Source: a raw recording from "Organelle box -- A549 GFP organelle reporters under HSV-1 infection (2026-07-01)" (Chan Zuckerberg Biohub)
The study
Live A549 human lung adenocarcinoma cells, each well carrying one GFP-tagged organelle marker, are left uninfected or given mCherry-tagged herpes simplex virus 1 (HSV-1) at MOI 3 and imaged on a spinning-disk confocal every 3 h. The collection allows organelle markers to be compared with and without infection.

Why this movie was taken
It is one of 16 infected fields for this marker; 9 uninfected fields are in well A6. Nobody chose it for what it shows. Four panels show one field: top left, GFP-CLTA (marker for clathrin-coated vesicles), a maximum projection that may not span the whole cell depth; top right, label-free phase, one plane; bottom left, virus mCherry, which fills infected cells, one plane; bottom right, Hoechst (DNA), one plane. There are only 4 frames, at 0, 3, 6 and 9 h after virus addition; later frames without cells in focus were cut. Scale 0.351 µm per pixel. Contrast is fixed, gamma 0.7; bright parts can saturate. Bleaching, drift and focus are uncorrected. Cells can move, divide or detach unseen between frames.

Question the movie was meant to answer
Do the CLTA signal, cell shape, nuclei and viral mCherry change over the hours after virus addition, and if so when and in which cells?

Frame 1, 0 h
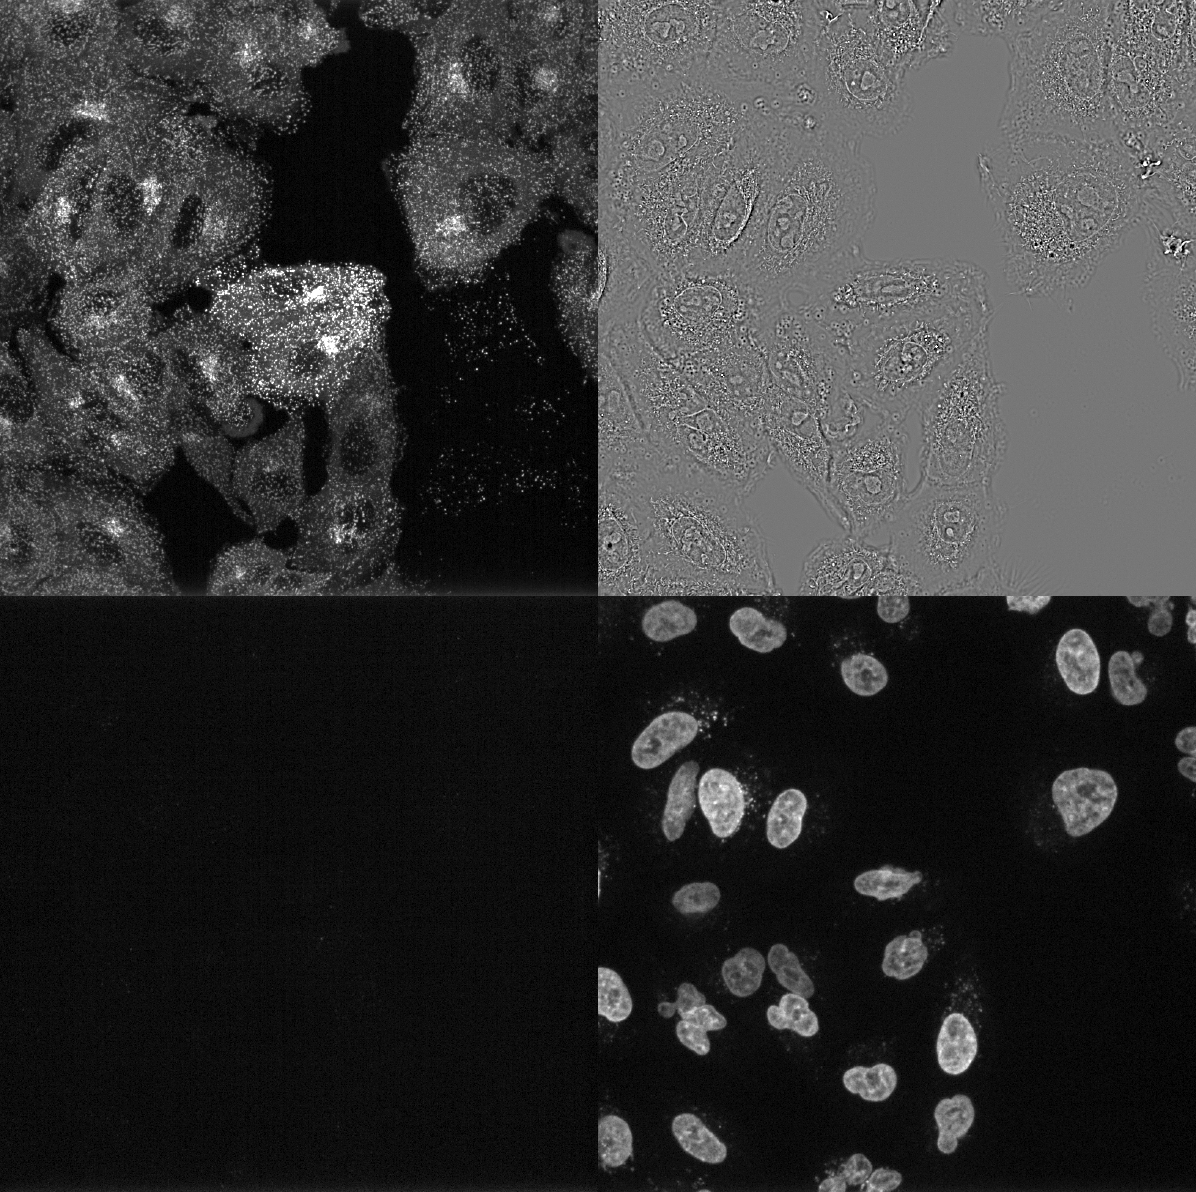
These A549 lung epithelial cells carry GFP on clathrin light chain A, a subunit of the coat that shapes vesicles budding from the plasma membrane during endocytosis and from the trans-Golgi network and endosomes during sorting. Coats assemble from a cytosolic pool and are stripped off again within about a minute in other cells, so each puncta pattern is a snapshot of constant turnover. HSV-1 will test this traffic: incoming capsids deliver DNA to the nucleus, and in other work the virus takes over transcription and later uses Golgi and endosomal membranes for envelopment.

At 0 h the cells look uninfected. No viral mCherry is detectable, as expected before viral gene expression. Clathrin puncta stud the spread cells, with a dense cluster beside many nuclei, probably trans-Golgi and recycling endosomes, over a diffuse cytosolic haze. Two adjoining cells carry far more marker than their neighbours, so expression already varies without infection. Puncta also lie on bare substrate where phase shows no cell body, perhaps clathrin-rich membrane left by cells that retracted. Cells lie flat in patches with open gaps. Hoechst shows textured chromatin in mostly oval nuclei, but several are lobed or fragmented, a baseline abnormality that cannot be blamed on the virus.

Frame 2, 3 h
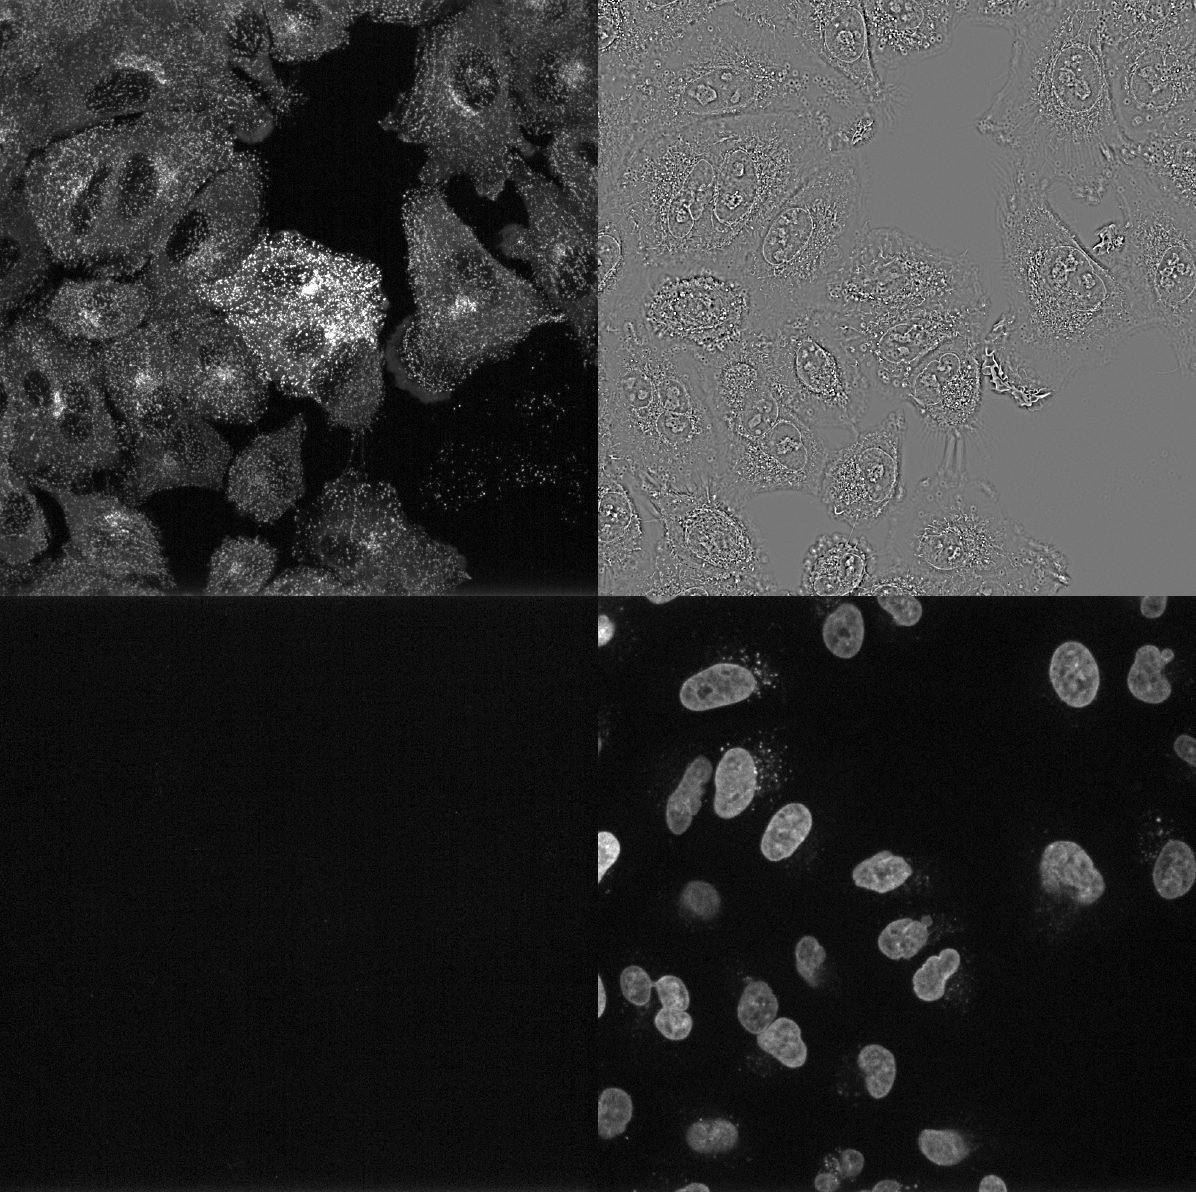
Viral protein expression still cannot be detected three hours after virus addition: mCherry stays at background in every cell. That doesn't rule out entry. In other work HSV-1 genomes reach the nucleus and immediate-early genes switch on within this time, but a reporter may need longer to accumulate.

The cells themselves have been moving. The large cell bordering the right-hand gap has become triangular and advanced into it, crawling over a patch of substrate puncta behind a thin, clathrin-poor lamella. Lower cells have pulled apart, leaving thin retraction fibres across a new gap. Uninfected A549 cells also move over these hours.

Clathrin puncta remain abundant. The cluster beside the nucleus looks slightly looser in several cells, but uninfected cells show a similar small loss of contrast, so this is no sign of viral dispersal. The two high expressers still stand out. In an uncovered substrate patch about 85% of puncta sit where they were at 0 h, too long-lived for cycling coats, which supports left-behind membrane.

Chromatin texture is little changed. Hoechst staining has dimmed by roughly a third, against about a tenth to a sixth in two uninfected fields. That could be an early effect of infection, but focus and dye differences between wells are not excluded.

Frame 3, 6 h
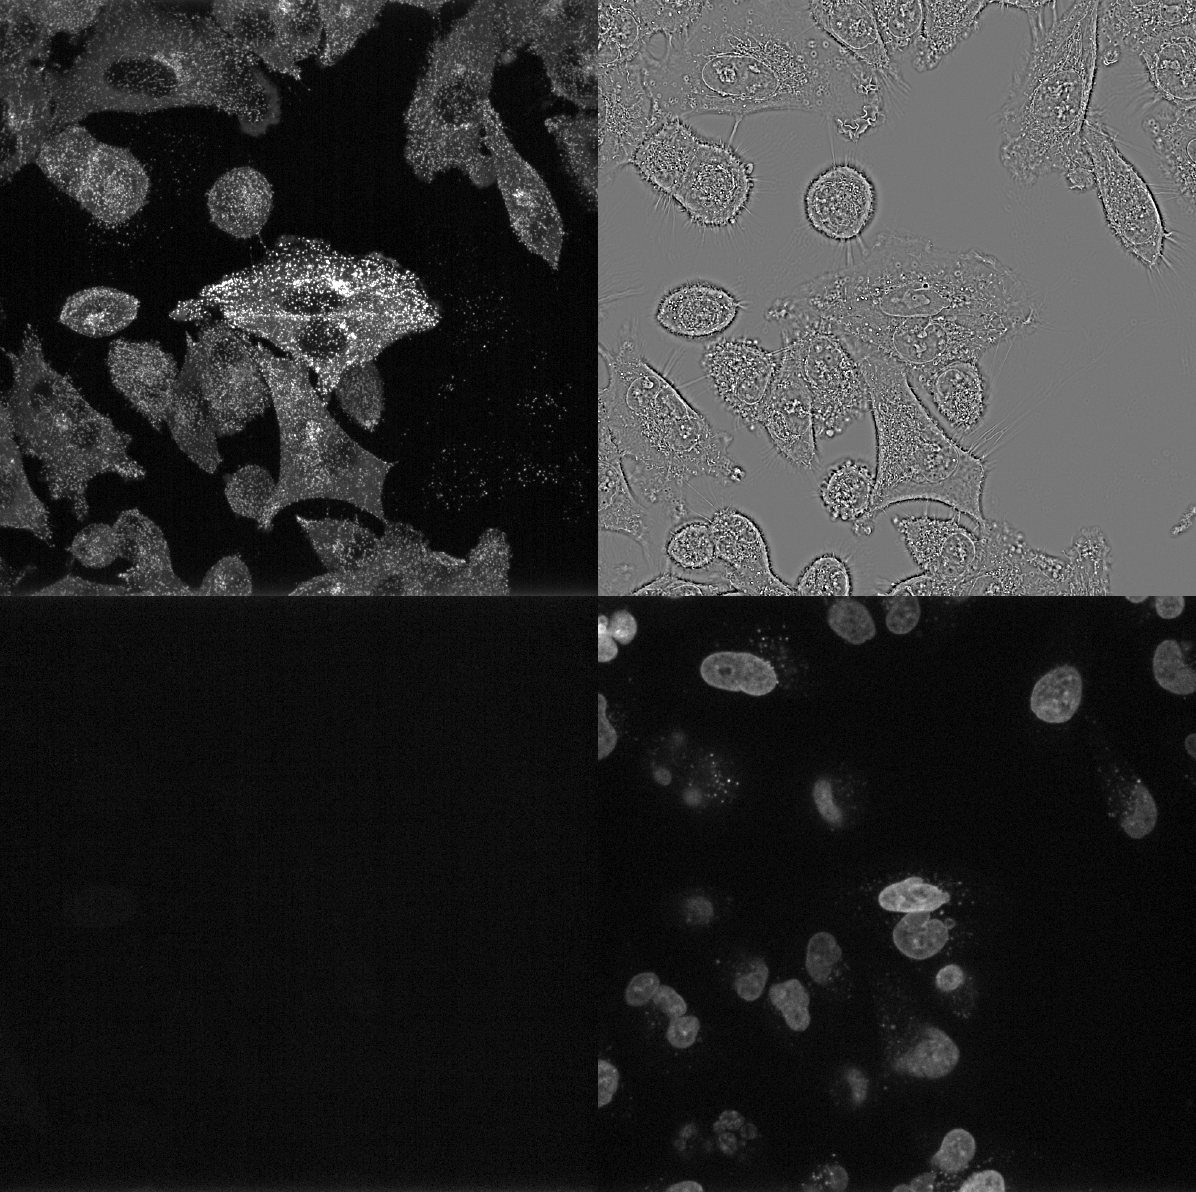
Many cells are now losing their grip on the substrate, an early cytopathic effect that fits HSV-1 infection. In the upper-left patch, broad cells have pulled in to compact, rounded bodies tethered by retraction fibres, and the sheet has opened: cells cover about 56% of the field, down from 77% at 3 h, while uninfected fields become more confluent. The virus probably disturbs actin and focal adhesions. No rounded cell shows the bright condensed chromosomes of mitosis. The first viral mCherry is a very faint glow in the compact, lens-shaped cell and in an elongated cell at the left edge of the field, with only marginal hints in a few others. Most retracted cells lack clear signal, so shape changes before the reporter is detectable.

Clathrin puncta now dot ground vacated by retracting cells, strengthening the left-behind-membrane idea. Where the triangular cell crossed a puncta patch and withdrew, some original puncta are still in place. In most rounded cells puncta look crowded and the perinuclear cluster is hard to pick out, perhaps only because the projection stacks a thicker cell; the lens-shaped cell still has one. The two high expressers remain spread. The upper keeps its cluster, while the lower's has shrunk to a few fragments.

Several nuclei look dim or broken, partly because rounding lifts them out of the Hoechst plane, so death cannot be inferred.

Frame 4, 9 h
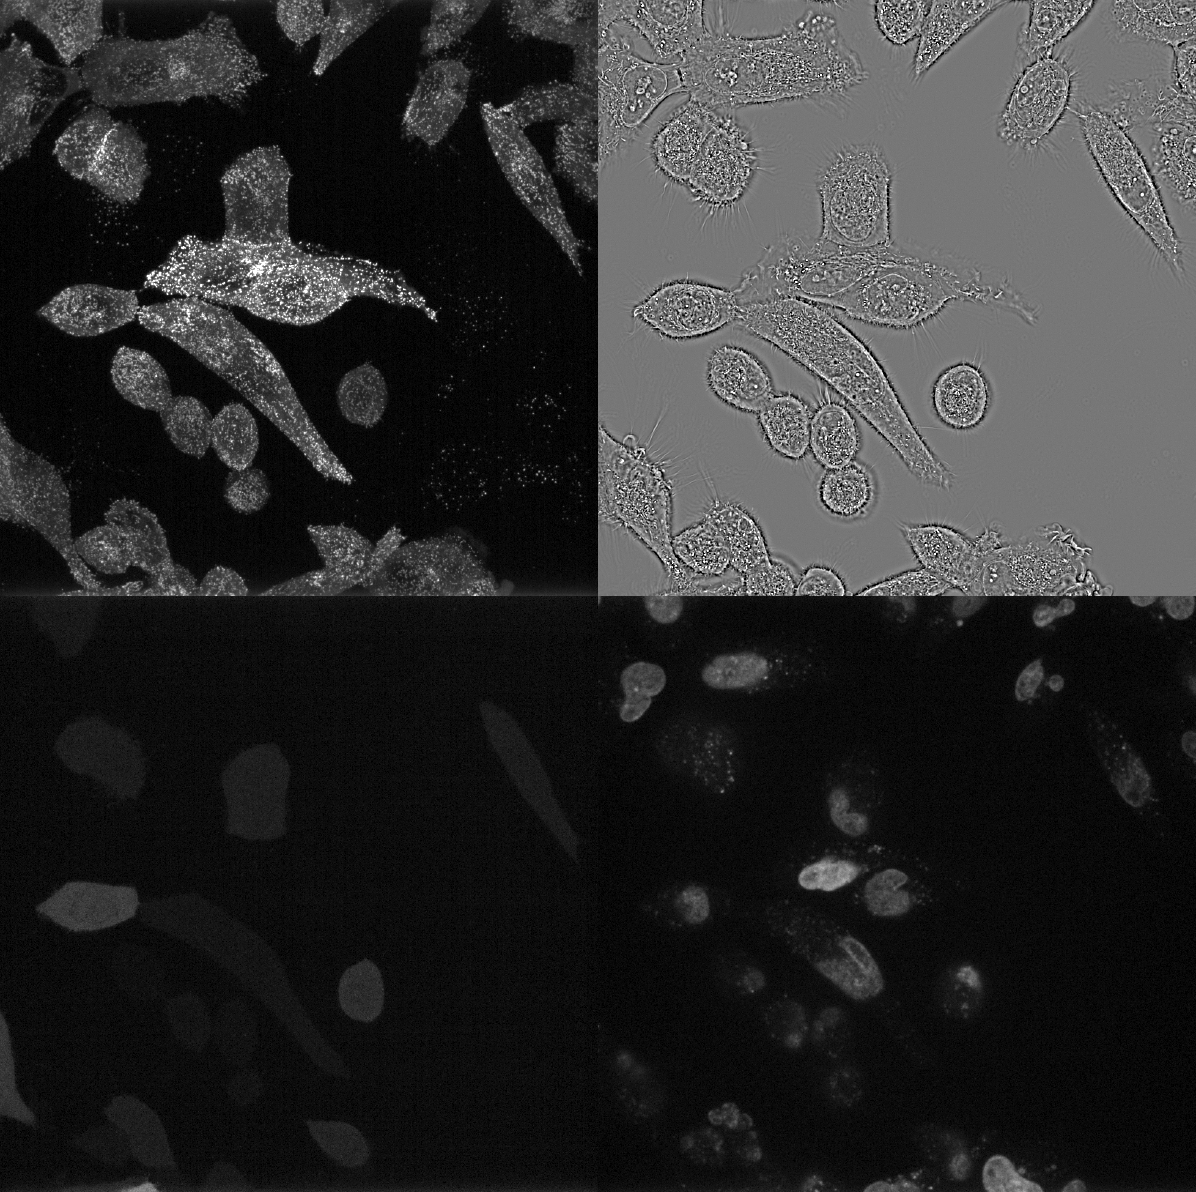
Viral gene expression is now clearly under way in many cells. The lens-shaped cell, among the first suspects at 6 h, is the strongest mCherry expresser, and the left-edge cell is also strong, confirming both calls. Signal also fills the isolated round cell, the upper-left pair and the spindle-shaped cell at right, and is faint in the rounded chain, a range of about 20-fold. At MOI 3 most cells should receive virus, so this spread probably reflects different viral doses and speeds of progress; in other work HSV-1 reporter onset varied by more than 3 h between cells (PMC5671993).

The broad cell that lay below the high expressers at 6 h has probably narrowed into a weakly positive spindle. Rounding is not one-way, however: the upper round cell has probably re-spread against the high expressers while turning mCherry-positive.

Perinuclear clathrin clusters are hard to find in most positive cells, which fits Golgi and endosomal dispersal, though thickness still confounds this. A spread, mCherry-negative upper-left cell keeps its cluster. The high expressers show no mCherry above background, and the upper keeps its cluster, although the lower cell has thickened. CLTA now lines the upper-left pair's contact, perhaps through membrane overlap or local trafficking.

Some nuclei look distorted or rim-stained. Other infected fields of this well show hollow nuclei with chromatin at the rim, as expected when viral replication compartments expand (PMC6832731), but here focus prevents firm assignment.

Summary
Clathrin coats assemble on membranes from a cytosolic pool, bud vesicles and come apart, so CLTA puncta report ongoing traffic at the plasma membrane, trans-Golgi and endosomes. HSV-1 delivers its genome to the nucleus and, in other work, then redirects transcription, the cytoskeleton and membrane traffic.

At 0 h A549 cells are spread, with scattered puncta and bright perinuclear clusters in many. By 3 h the cells have moved, some have pulled apart, and viral mCherry is undetectable. By 6 h many cells have retracted into compact bodies with retraction fibres, while only two, the lens-shaped cell and one at the left edge, show a very faint but distinct mCherry signal. By 9 h mCherry fills many compact or spindle-shaped cells at levels differing about 20-fold, which probably reflects unequal viral dose or pace. Puncta persist throughout, so clathrin still marks discrete structures, but clusters are hard to find in most positive cells. The two high CLTA expressers stay attached and show no mCherry above background.

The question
Largely answered for shape and mCherry. Viral mCherry is absent at 0 and 3 h, barely detectable in two cells at 6 h and clear in many at 9 h. Shape changes strongly by 6 h, before most cells show the reporter: cell cover falls from about 77% at 3 h to 56% at 6 h and 45% at 9 h, with similar falls in two other fields of this well, while two uninfected fields close to about 95%. The retraction therefore goes with infection, although one infected and one uninfected well were compared. Several spread cells remain without mCherry.

CLTA answers are weaker. The slight loosening of clusters at 3 h also occurs in uninfected cells. At 6 and 9 h clusters are hard to see in many retracted cells, but rounding and projection prevent a firm claim of redistribution. Hoechst staining dims from 3 h onward, faster than in uninfected fields, with focus contributing once cells round. Hollow nuclei with chromatin at the rim are clear at 9 h in other infected fields of the well but uncertain here; lobed nuclei are a baseline trait.

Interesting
1. CLTA puncta stay on bare substrate from 0 to 9 h, about three quarters of one patch holding position throughout, and more appear where cells retract. They are probably left-behind membrane, perhaps from long-lived adhesive clathrin plaques, which in other cells contain integrin αVβ5 (PMC10225744). I'm confident they persist, unsure what they are. They predate infection and are sparser in the other fields examined, infected or not. Test with a membrane dye, integrin αVβ5 staining and photobleaching: detached remnants should not recover.

2. The two brightest CLTA cells resist full rounding and lack mCherry at 9 h. High CLTA could impair viral entry, or these cells could simply have received less virus or progressed more slowly. Confidence is low: there are only two adjoining cells, and several spread cells with ordinary CLTA are equally negative. Test by correlating single-cell CLTA with mCherry timing across all 16 fields, then varying CLTA expression.

3. Rounding and reporter strength are partly uncoupled: the rounded chain is only faintly positive at 9 h, and one round cell has probably re-spread while becoming positive. Adhesion loss may follow early viral proteins or signals from neighbours. Confidence is moderate, because 3 h gaps limit tracking. Test with frequent imaging, immediate-early staining and UV-inactivated virus.

